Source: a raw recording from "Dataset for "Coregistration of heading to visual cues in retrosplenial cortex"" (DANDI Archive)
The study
The authors image calcium activity in posterior dysgranular retrosplenial cortex of awake, head-fixed mice in a round, air-floated chamber with visual cues on its wall, to study how heading and visual landmarks are related there. Across the collection, heading changes by motor, by the mouse's paws or by turning the mouse; local excitatory neurons or incoming axons are imaged.

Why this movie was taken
It is one of many recordings, not chosen for what it shows. A motor turns wall and floor around female mouse SKKS127 (first rotation block; lighting at each moment not given). Excitatory neurons express GCaMP6s (Slc17a7-Cre transgenic; brighter when calcium rises). One grey two-photon panel, 1.63 µm per pixel, about 780 µm across. 150 frames, 0-59.6 s, about 0.4 s apart (10 raw frames/s as in the paper; the file states about 20). The chamber is already turning at 0 s, heading 261 degrees and increasing about 21 degrees/s; full turns end at 16.7, 33.4 and 50.1 s. Cue positions not recorded. Excerpt of a longer recording: four raw frames averaged, centre cropped, lightly smoothed, fixed contrast, sideways motion corrected; focus shifts may remain.

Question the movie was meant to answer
Does the fluorescence of individual neurons change as the chamber turns, and is any change related to heading across successive turns?

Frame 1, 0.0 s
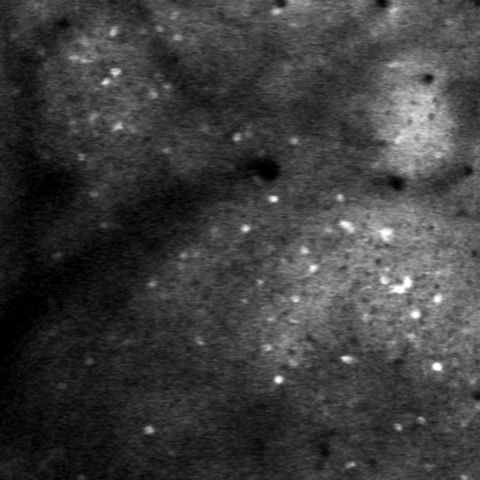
The tissue is posterior dysgranular retrosplenial cortex, where excitatory neurons combine visual input with heading signals known from other work to arrive through the anterior thalamus and connected cortex. Spiking admits calcium, GCaMP6s binds it and brightens, and the signal then fades over a second or more, so at 21 degrees/s a cell's fluorescence should trail its spiking by tens of degrees. The mouse's head is fixed while wall and floor turn, so its vestibular organs sense no rotation. Any heading signal must come from moving landmarks, when lit, the floor under the paws, or internal estimates.

At heading 261 degrees, a few dozen scattered cell bodies, roughly 12-18 µm across, stand out from a haze of labelled dendrites and axons, most strongly in the lower-right tissue, where two or more touching cells form the brightest cluster. Many small dark gaps there are probably quiet cell bodies or nuclei that hold little bright indicator. Unlabelled blood vessels appear as dark round profiles, and the broad dark diagonal is probably the shadow of a surface vessel, so dimness beneath it need not mean silence. One frame cannot separate firing from high resting fluorescence; heading tuning would require a cell to brighten at the same heading on successive turns.

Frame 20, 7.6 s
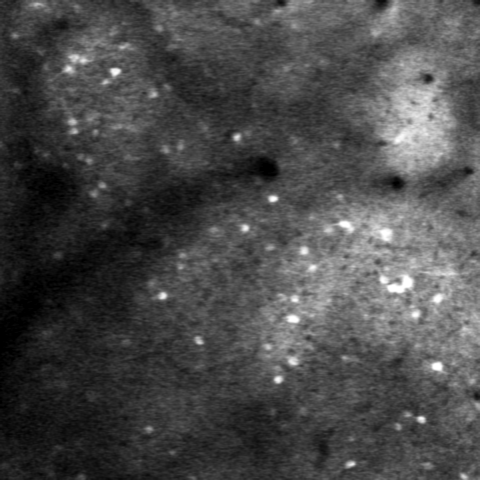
Different excitatory neurons are active as the chamber turns about 164 degrees, to a heading near 65 degrees. A cell left of the bright cluster, barely visible at first, brightens abruptly at 5.6 s (near 22 degrees), peaks around 6.8 s and stays bright. Farther left, beside the vessel shadow, another stands out only at 7.2-7.6 s, and a third, below it in the dimmer tissue, jumps at 7.6 s. Meanwhile, a cell below the cluster fades over several seconds, as expected when firing slows and GCaMP6s releases calcium. Because cells rise and fall while vessels and many neighbours stay put, calcium changes explain this better than a focus shift.

Two of the cluster's cells brighten by 2.4 s, and the cluster then stays bright for over 100 degrees. Most of it is at the top of the display range, so sustained firing, broad tuning and high resting fluorescence cannot be told apart. One neuron above it dims, brightens, dims and brightens again within half a turn, which fits irregular bursts better than one preferred heading. Such staggered activity could reflect heading, passing landmarks, paw movement or arousal; the test is whether cells repeat about 16.7 s later.

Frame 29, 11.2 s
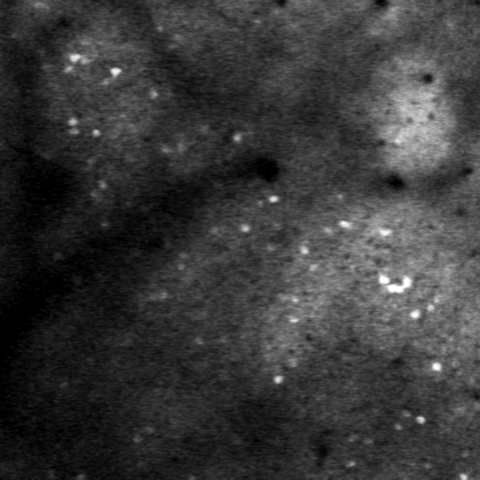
Activity passes to other excitatory neurons as heading advances from about 65 to 142 degrees. The shadow-side cell that stood out at 7.6 s falls to about half by 10 s, as calcium clears after a burst. The cell left of the cluster that brightened near 22 degrees declines much more slowly and still holds over half its peak at 11.2 s, so it probably kept firing at a lower rate. Just below the cluster, one neuron dims while its close neighbour appears at 8.8 s (near 91 degrees), peaks around 9.6-10 s and then weakens. Another, nearer the vessels above, is brightest at about 8.8-10 s. Opposite changes in near neighbours argue against focus alone, although the haze also dims by 11.2 s, perhaps from less shared neuropil activity or a small focus shift.

The cluster is not one unit: its leftmost cell, already bright around 2-4 s, eases and then strengthens again by 9.6 s, while the others stay bright. This staggering would fit cells preferring different headings, but within one turn it fits unrelated bursts equally well.

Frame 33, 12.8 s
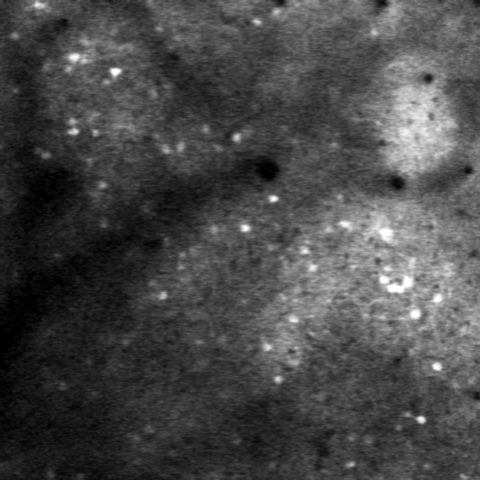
Part of the excitatory network becomes more active as heading advances from about 142 to 177 degrees, though the last step may include a small focus shift. The clearest single-cell response is just right of the bright cluster: a neuron faint at 11.2 s brightens by 12.0 s (near 160 degrees) and stays bright, while its touching neighbour fades. Calcium probably entered it during a burst, and the two cells evidently do not share their timing.

By 12.8 s the haze of dendrites and axons brightens across much of the tissue, with several scattered cell bodies and thin processes near the cluster also emerging. Shared input, perhaps from a landmark, paw movement or arousal, could recruit many neurons together. However, some vessel outlines change at the same time, so part of this may be a slightly different depth. The neuron beside the cluster brightened before this step, making it the better candidate to check near 160 degrees on the next turn, around 28.7 s.

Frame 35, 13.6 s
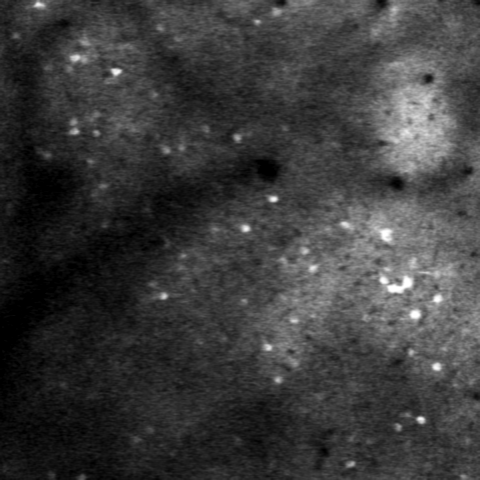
The broad brightening fades almost as fast as it arrived as heading advances from about 177 to 194 degrees. The haze of dendrites and axons dims over much of the tissue within 0.8 s. A brief shared input could end this way, but the fall is quick for GCaMP6s. A small dark vessel profile in the diagonal shadow also disappears, and a thin process right of the cluster comes into view, so a change in depth probably contributes. This weakens the case that the tissue was recruited together at 12.8 s.

Against this dimming, a faint cell beside a bright neuron well below the cluster brightens by 13.2 s and stays visible; another, between it and the cluster, also emerges. Either could have fired, but both could have come into focus. The cluster and the neuron just right of it remain bright, consistent with continued firing or calcium not yet cleared, so the check near 28.7 s still stands.

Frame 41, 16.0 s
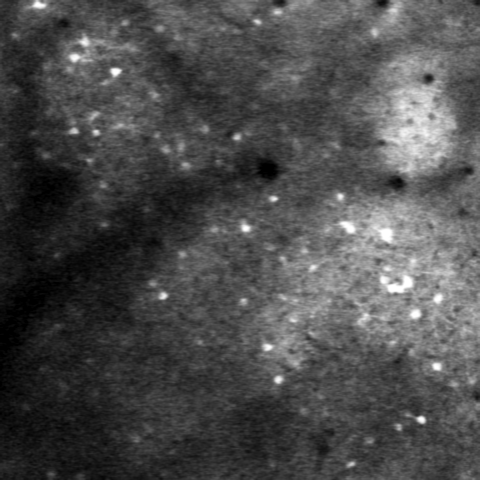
Two neighbouring excitatory neurons above and left of the bright cluster become active at different times as heading advances from about 194 to 246 degrees. The one nearer the vessels, absent at 13.6 s, emerges by 14.4 s (near 211 degrees) and strengthens to 16.0 s, as expected if repeated spiking builds up calcium. The other dims through 14.8 s, then brightens sharply from 15.6 to 16.0 s (near 246 degrees), probably a burst, as its touching partner also brightens. If heading drives them, they should recover near 31 and 33 s.

The shadow-side cell that was bright near 65 degrees at 7.6 s brightens again at 15.6-16.0 s, far from that heading, so one preferred direction does not explain it. The haze also brightens then, and an elongated, still diffuse cell comes up below and left of the cluster from 14.8 s. However, the small vessel profile in the diagonal shadow returns too, so depth probably contributes, as at 12.8 s. The vessel-side neuron emerged before this shift, making it the cleaner response. The cluster and the neuron just right of it remain bright, arguing against narrow heading tuning.

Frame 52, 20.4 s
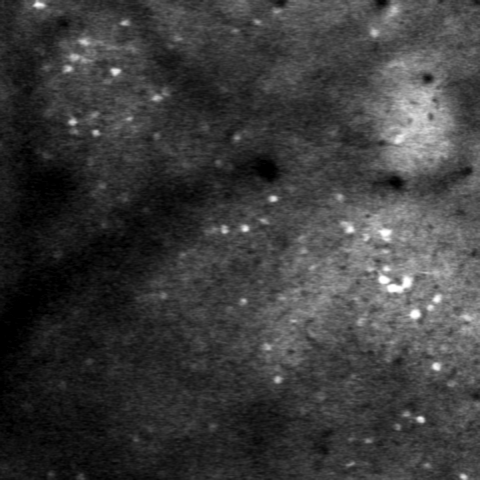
The second turn begins at 16.7 s, and different excitatory neurons are active again as heading advances from about 246 to 341 degrees. A small cell above and left of the cluster brightens abruptly at 16.4 s (near 254 degrees), holds for about 2 s and fades, a burst-like response. Below and left of the cluster, an elongated cell climbs to a peak at 18.0 s (near 289 degrees) and is fading by 20.4 s. Right of the cluster, the touching neighbour that faded near 160 degrees brightens by 17.6 s (near 280 degrees), then weakens by 20.4 s while its partner stays visible; it first rose near 91 degrees, so it has no single preferred heading here. A cell beside the vessel shadow rises from 16.8 s and is bright by 17.6 s, and one in the upper-left tissue strengthens to 18.4 s.

Of the touching pair that rose at 16.0 s, both fade by 18.4-18.8 s, and one recovers strongly at 19.6 s (near 324 degrees) while the other recovers little. Their vessel-side neighbour stays bright until 18.8 s, then fades. Such opposite timing favours separate calcium responses, and the early recovery fits repeated bursts better than one preferred heading near 246 degrees. The cluster's leftmost cell dips briefly around 17.2 s and is strong again by 18.4 s. The haze fluctuates and a small vessel profile disappears again, so the final dimming may partly reflect depth.

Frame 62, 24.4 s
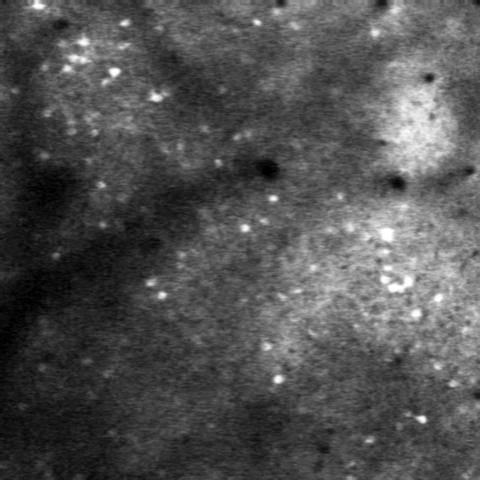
Some excitatory neurons quieten while others activate as heading passes through north to about 67 degrees, nearly one full turn after 7.6 s. Of the touching pair above and left of the bright cluster, the cell that recovered at 19.6 s weakens by 21.2-21.6 s, so its second burst was short. Right of the cluster, the smaller touching neighbour is lost by 22.4 s while its partner stays bright. Beside the vessel shadow, the same cell that stood out at 7.6 s brightens at 22.0 s and again at 24.0-24.4 s (near 58-67 degrees). This is a return close to its first heading, but the cell was also bright near 177 and 246 degrees in between, so the match alone does not show tuning.

At 24.4 s the haze, scattered somata and fine processes brighten broadly. Small vessel profiles reappear with them, so a depth shift, perhaps from the mouse moving, probably contributes, and a second shadow-side cell appearing only then is ambiguous. The cluster's leftmost cell weakens despite this brightening, suggesting a real decline in its calcium.

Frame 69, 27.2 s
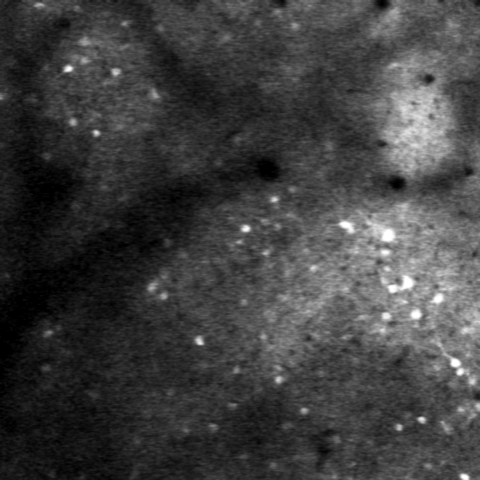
Activity moves to new excitatory neurons as heading advances from about 67 to 127 degrees, during the strongest and longest broad brightening so far, which lasts from 24.4 s to about 26.8 s. Just below the bright cluster, a neuron emerges at 24.8 s (near 76 degrees), is near its peak by 25.2 s and stays bright. It is about 70 µm from the smaller neighbour that responded near 91 degrees on the first turn, so the two are different cells. Well to the left, the cell in the dim tissue that rose near 65 degrees at 7.6 s jumps again at 24.8 s (near 76 degrees) and then decays, a candidate repeat. Above and left of the cluster, one of the touching pair strengthens to 26.8 s (near 119 degrees); it was bright around 10 s too, but across a wide range of headings.

The cluster's leftmost cell fades by 26.4 s (near 110 degrees), where it was strong one turn earlier, and the right-hand of its two lower cells also begins to dim.

Toward the lower right, two adjoining cell bodies appear at 24.8-25.2 s, and a thin process, probably a dendrite, becomes clear. Calcium may fill both soma and dendrite during firing, but the upper-left cells and haze dim over the later part of this interval, so a tilt or depth shift may contribute.

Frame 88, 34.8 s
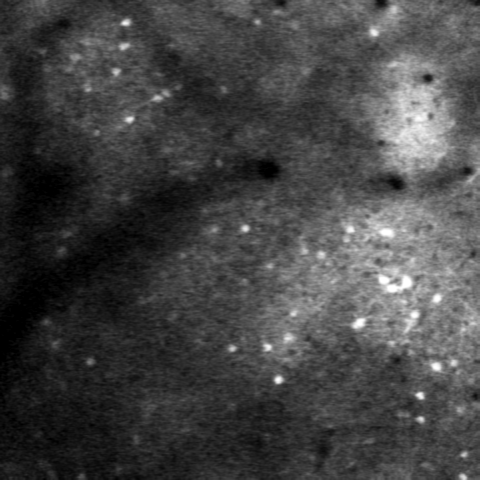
The second turn ends and the third begins at 33.4 s as heading goes from about 127 to 291 degrees, and several normally bright neurons fall quiet together. A persistent neuron well below and left of the cluster, another toward the lower right and cells above and left all decline to a low around 32.0 s. Several rebound at 32.4-32.8 s (near 239-248 degrees) as the haze rises. Shared input could silence and recruit them, but a slow depth drift that then reverses would look similar.

The heading checks mostly fail. The neuron just right of the cluster is brightest near 28.4 s (near 153 degrees), roughly as predicted, but it was already bright and swings by a similar amount elsewhere. Above and left, the cell that peaks at 32.0 s is a different neuron, silent at 16.0 s. One of the touching pair that burst at 16.0 s does brighten again at 32.4-32.8 s, though only with the shared rebound. Their vessel-side neighbour, due near 31 s, stays faint; the cell that brightens at 34.4 s is the pair's other member. Just below it, a small cell bursts at 34.0 s.

The cluster's leftmost cell fades until 29.6 s, then recovers within 0.4 s at 30.0 s (near 188 degrees). Toward the lower right, the soma with the dendrite fades while an adjacent cell brightens at 34.4 s, favouring separate calcium responses. Below and left of the cluster, the elongated cell that peaked near 289 degrees one turn earlier bursts again at 34.4 s (near 283 degrees), the best candidate repeat so far; a companion beside it has been bright since about 31 s.

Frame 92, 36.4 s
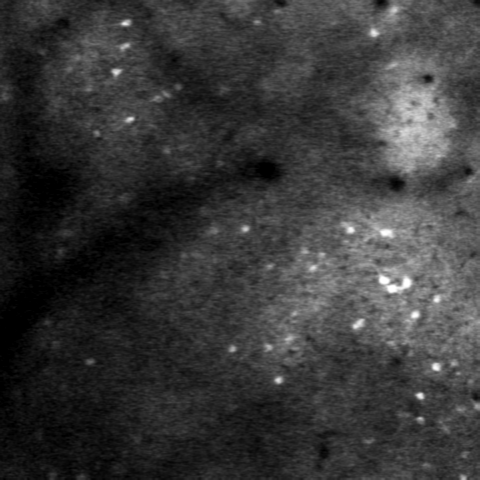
Activity shifts among small groups of excitatory neurons above and left of the bright cluster as heading advances from about 291 to 326 degrees. One cell, quiet at 34.8 s, comes back at 35.2 s (near 300 degrees) and stays bright to 36.4 s, while its neighbour toward the vessels fades from 36.0 s. Closer to the vessels, a touching partner of the neuron that brightened at 34.4 s appears by 35.2 s, peaks at 35.6 s and weakens by 36.4 s. These look like separate bursts. The small cell just below that pair loses most of its signal over about 1.6 s after its burst at 34.0 s; such a smooth decline fits GCaMP6s releasing calcium better than a change of depth.

The elongated neuron below and left of the cluster declines gradually, as expected if its burst at 34.4 s ended. The haze and a fine process also dim, so reduced neuropil activity and focus are hard to separate. Most of the cluster stays at the top of the display range, so it shows no sign of narrow tuning, but smaller changes there would be hidden. The active cells can be checked near 52 s.

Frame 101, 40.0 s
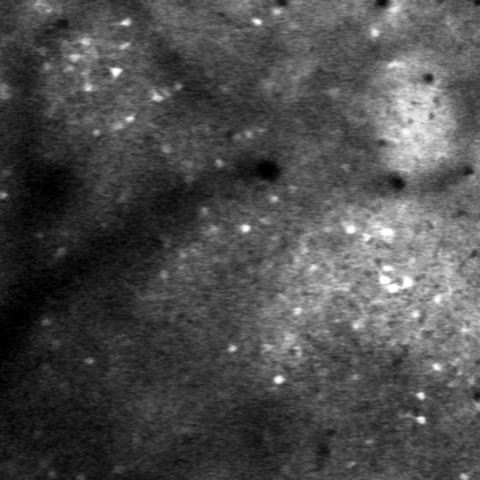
Some excitatory neurons around the bright cluster start responding as heading passes through north, from about 326 to 43 degrees, while others fall silent. Just above the cluster, a neuron brightens gradually from about 36.4 s and more steeply from 38.8 s (near 17 degrees), as expected if continued spiking builds up calcium. Below and left, a faint cell strengthens abruptly at 38.8 s and is brightest at 39.2 s. It lies about 14 µm from the neuron that responded near 22-48 degrees on the first turn; that neuron itself stays silent, so this is not a repeat. The elongated neuron that burst at 34.4 s keeps fading as its calcium clears, and another cell below the cluster also dims, even against the brighter haze at 40.0 s.

The check near 39 s fails: the shadow-side neuron that was bright at 7.6 and 24.4 s shows no response on this pass. A faint cell visible near it is a different one, slightly nearer the vessels. Many upper-left cells appear at 37.6 s, fade together at 38.4 s and return by 38.8 s, which is too fast and coordinated for ordinary GCaMP6s decay. Depth shifts probably contribute there, and perhaps to the widespread brightening at 40.0 s.

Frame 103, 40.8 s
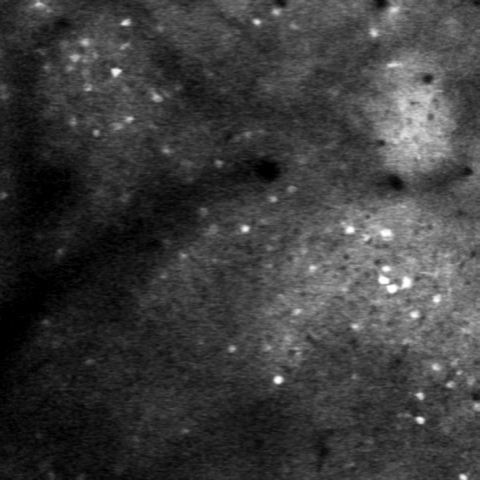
The network's broad brightening at 40.0 s does not last. As heading advances from about 43 to 61 degrees, the haze of dendrites and axons dims step by step over 0.8 s. Shared neuropil activity could be falling, but several small dark profiles sharpen around the cluster and a row of faint somata near the large central vessel gives way to a thin process. A slightly different depth therefore probably contributes, strengthening that reading of 40.0 s. Most of the cluster stays bright, but the right-hand of its two lower cells, which has been losing brightness since about 26 s, drops again and is now little more than a bridge to its neighbour.

Against the dimming, a cell just below that vessel appears at 40.4 s (near 52 degrees) and stays visible, as do one in the upper-left tissue and another toward the lower right. Each may have begun firing, but their joint arrival with the depth change makes this uncertain. The neuron just above the cluster remains bright, supporting a real calcium rise there. The shadow-side neuron bright on the two earlier passes stays silent, so its repeat near this heading is not upheld.

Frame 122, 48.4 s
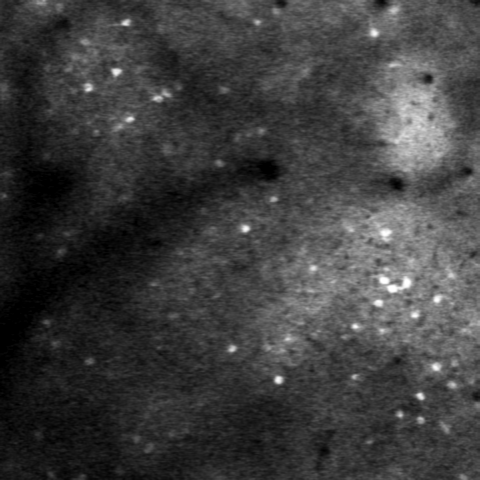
Excitatory neurons around the bright cluster hand activity on as heading advances from about 61 to 224 degrees. Above and left of it, a cell brightens abruptly at 42.0 s (near 86 degrees) and declines over several seconds. It was also bright near 73-125 degrees on the first turn but stayed faint through this range on the second, so it does not repeat reliably. The neuron just above the cluster fades slowly and unevenly from about 41 s, as expected if its firing slowed.

Just below the cluster, a neuron emerges at 44.4 s (near 138 degrees) and stays bright. It is not one of the cells that responded near there on the first two turns: all three occupy different positions, so each turn recruited a different neuron. A further cell below it bursts at 46.4 s (near 181 degrees). The neuron just right of the cluster is at its dimmest between about 43 and 46 s (near 112-173 degrees) and recovers only at 46.4 s, the opposite of the response near 160 degrees seen on the first turn.

Haze brightens at 42.0, 44.0 and 46.0 s, where depth may contribute, but these opposite, lasting changes in near neighbours favour separate calcium responses.

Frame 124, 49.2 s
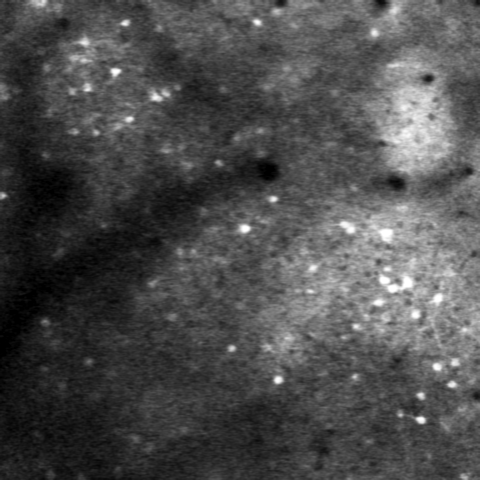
Two touching excitatory neurons above and left of the bright cluster become active as heading advances from about 224 to 241 degrees. Both are faint at 48.0 s and then brighten sharply at 49.2 s, as expected if a burst loads GCaMP6s with calcium. The same pair brightened near 246 degrees on the first turn, and one of the two moderately near 239-248 degrees on the second, so it is a candidate for a heading-related response across three turns. The candidate is weak: each rise came with a rise in haze, and the pair also brightened near 324 degrees and, only 3 s before this, near 181 degrees. Its vessel-side neighbour, active near 211 degrees on the first turn, has again failed to return.

The haze, many upper-left cells and a thin process below and right of the cluster also emerge at 49.2 s, so depth may exaggerate the rise. Against that brightening, a neuron below and left of the cluster dims. Toward the lower right, one cell strengthens from 48.8 s while its neighbour weakens, favouring some separate calcium changes. Most of the cluster stays bright.

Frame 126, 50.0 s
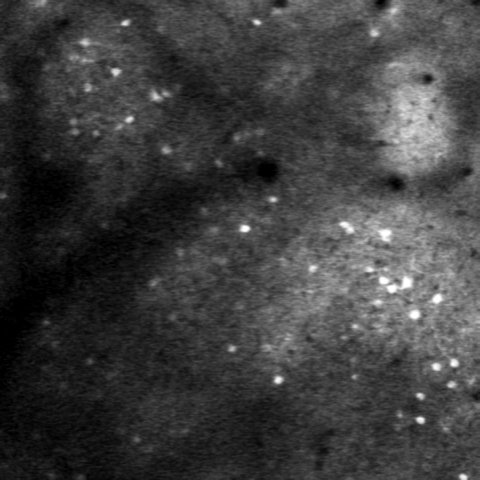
The two touching excitatory neurons above and left of the bright cluster keep their calcium high as heading advances from about 241 to 259 degrees. They stay bright while the haze of dendrites and axons, and many upper-left cells, dim by 50.0 s. Their rise at 49.2 s was therefore probably more than a passing depth change, although slow GCaMP6s decay could also sustain their brightness after firing slows.

Just above and left of the cluster, a small cell jumps from almost nothing to bright at 50.0 s (near 259 degrees). The same spot brightened abruptly at 16.4 s (near 254 degrees), so this is a second response at almost the same heading two turns apart, but it was silent when that heading passed at about 33 s. A small cell beside it weakens and a thin process fades at the same time, so depth may contribute.

Other neurons change in opposite directions. The cell below the cluster strengthens by 49.6 s and stays bright, while one below and left weakens slightly, and a cell near the lower-right edge of the tissue strengthens from 49.2-49.6 s.

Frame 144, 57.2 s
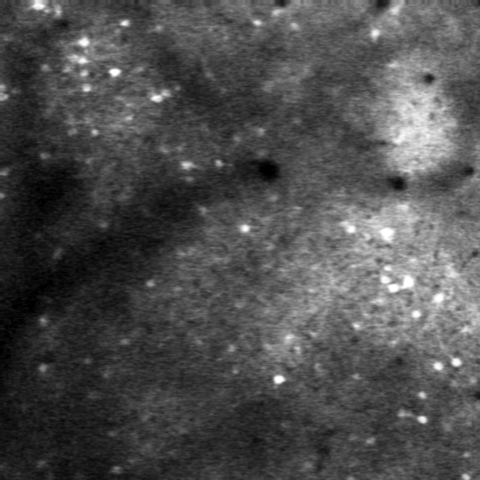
Several excitatory neurons above and left of the bright cluster finish their responses as heading advances from about 259 through north to 54 degrees. One of the touching pair that brightened near 241 degrees stays bright through 52.4 s and fades by 54.8 s, while the other dims only partly, as expected if firing slowed at different times. The small cell that jumped at 50.0 s also decays over about 3 s, a course that fits clearing calcium after a burst rather than a passing depth change. Nearby, another cell is bright from 51.6 to 52.8 s (near 293-319 degrees). It is not the cell that came back near 300 degrees one turn earlier, which is already bright before this and does not change there.

The elongated neuron below and left of the cluster, which responded near 289 and 283-310 degrees on the first two passes, stays silent as that range goes by at 51-52.4 s, so its repeat fails on the third. The cluster's leftmost cell dims by 56.0 s while the rest of the cluster stays bright.

From 56.8 s haze, many upper-left cells and a shadow-side cell brighten together, so depth probably contributes. Similar brightening at 7.2-7.6, 24.4 and 40.0 s fell near this heading; movement recurring each turn could mimic heading tuning, although other brightenings came at different headings.

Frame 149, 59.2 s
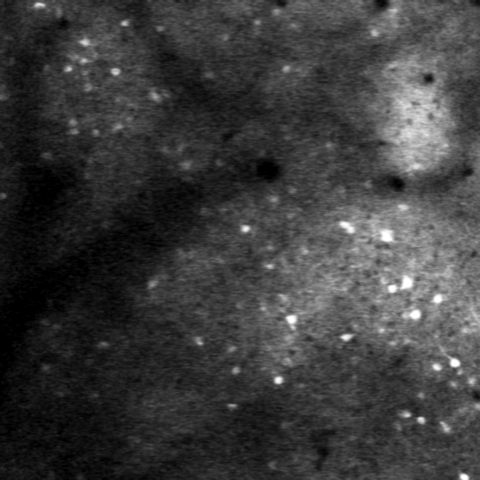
Excitatory neurons below and left of the bright cluster switch on as heading advances from about 54 to 97 degrees. One begins to rise at 57.6-58.0 s, is bright by 58.4 s (near 80 degrees) and keeps strengthening, with a short process attached. It is the neuron that burst at 5.6 s (near 22 degrees), so it has returned at a later heading after staying silent when that part of the turn passed twice in between. Another, closer to the cluster, climbs from 57.6 s and is strong by 58.8 s. Both probably fired bursts, since they strengthen while the haze dims. Well to the left, the cell in the dim tissue that rose at 7.6 and 24.8 s rises again at 57.6-58.0 s (near 63-71 degrees), though it responded only weakly near 40-42 s. Meanwhile, the cluster's leftmost cell fades.

Above and left of the cluster, one of the touching pair strengthens from 57.2 s; it also brightened between about 86 and 135 degrees on earlier turns, but at many other headings too. Toward the lower right, a soma's dendrite becomes clear by 58.0 s, but changing depth may reveal it, as the upper-left cells fade too.

Over about three and a half turns, individual neurons clearly change, but only a few candidate responses recur near one heading, none on every pass; the movie does not establish tuning.

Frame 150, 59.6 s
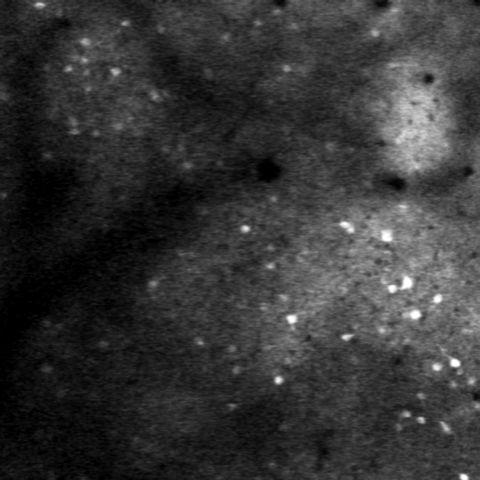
The excitatory network shows no clear new response as heading advances from about 97 to 106 degrees. The neurons that switched on below and left of the bright cluster at 58.4-58.8 s stay bright, as do the touching pair above and left of it. This fits continued firing, but 0.4 s is also too short for GCaMP6s to release much calcium after a burst, so the two cannot be separated. The cluster's leftmost cell remains faint while its partners stay bright.

Haze and many upper-left cells dim slightly further. Small dark profiles, probably vessels or quiet cell bodies, appear or sharpen around the cluster, and the lower-right soma's dendrite is traced less continuously, so a small depth change explains this better than a shared fall in activity. The recording ends before the pair's decay can be seen, leaving its candidate repeat near 86-119 degrees unconfirmed and heading tuning still not established.

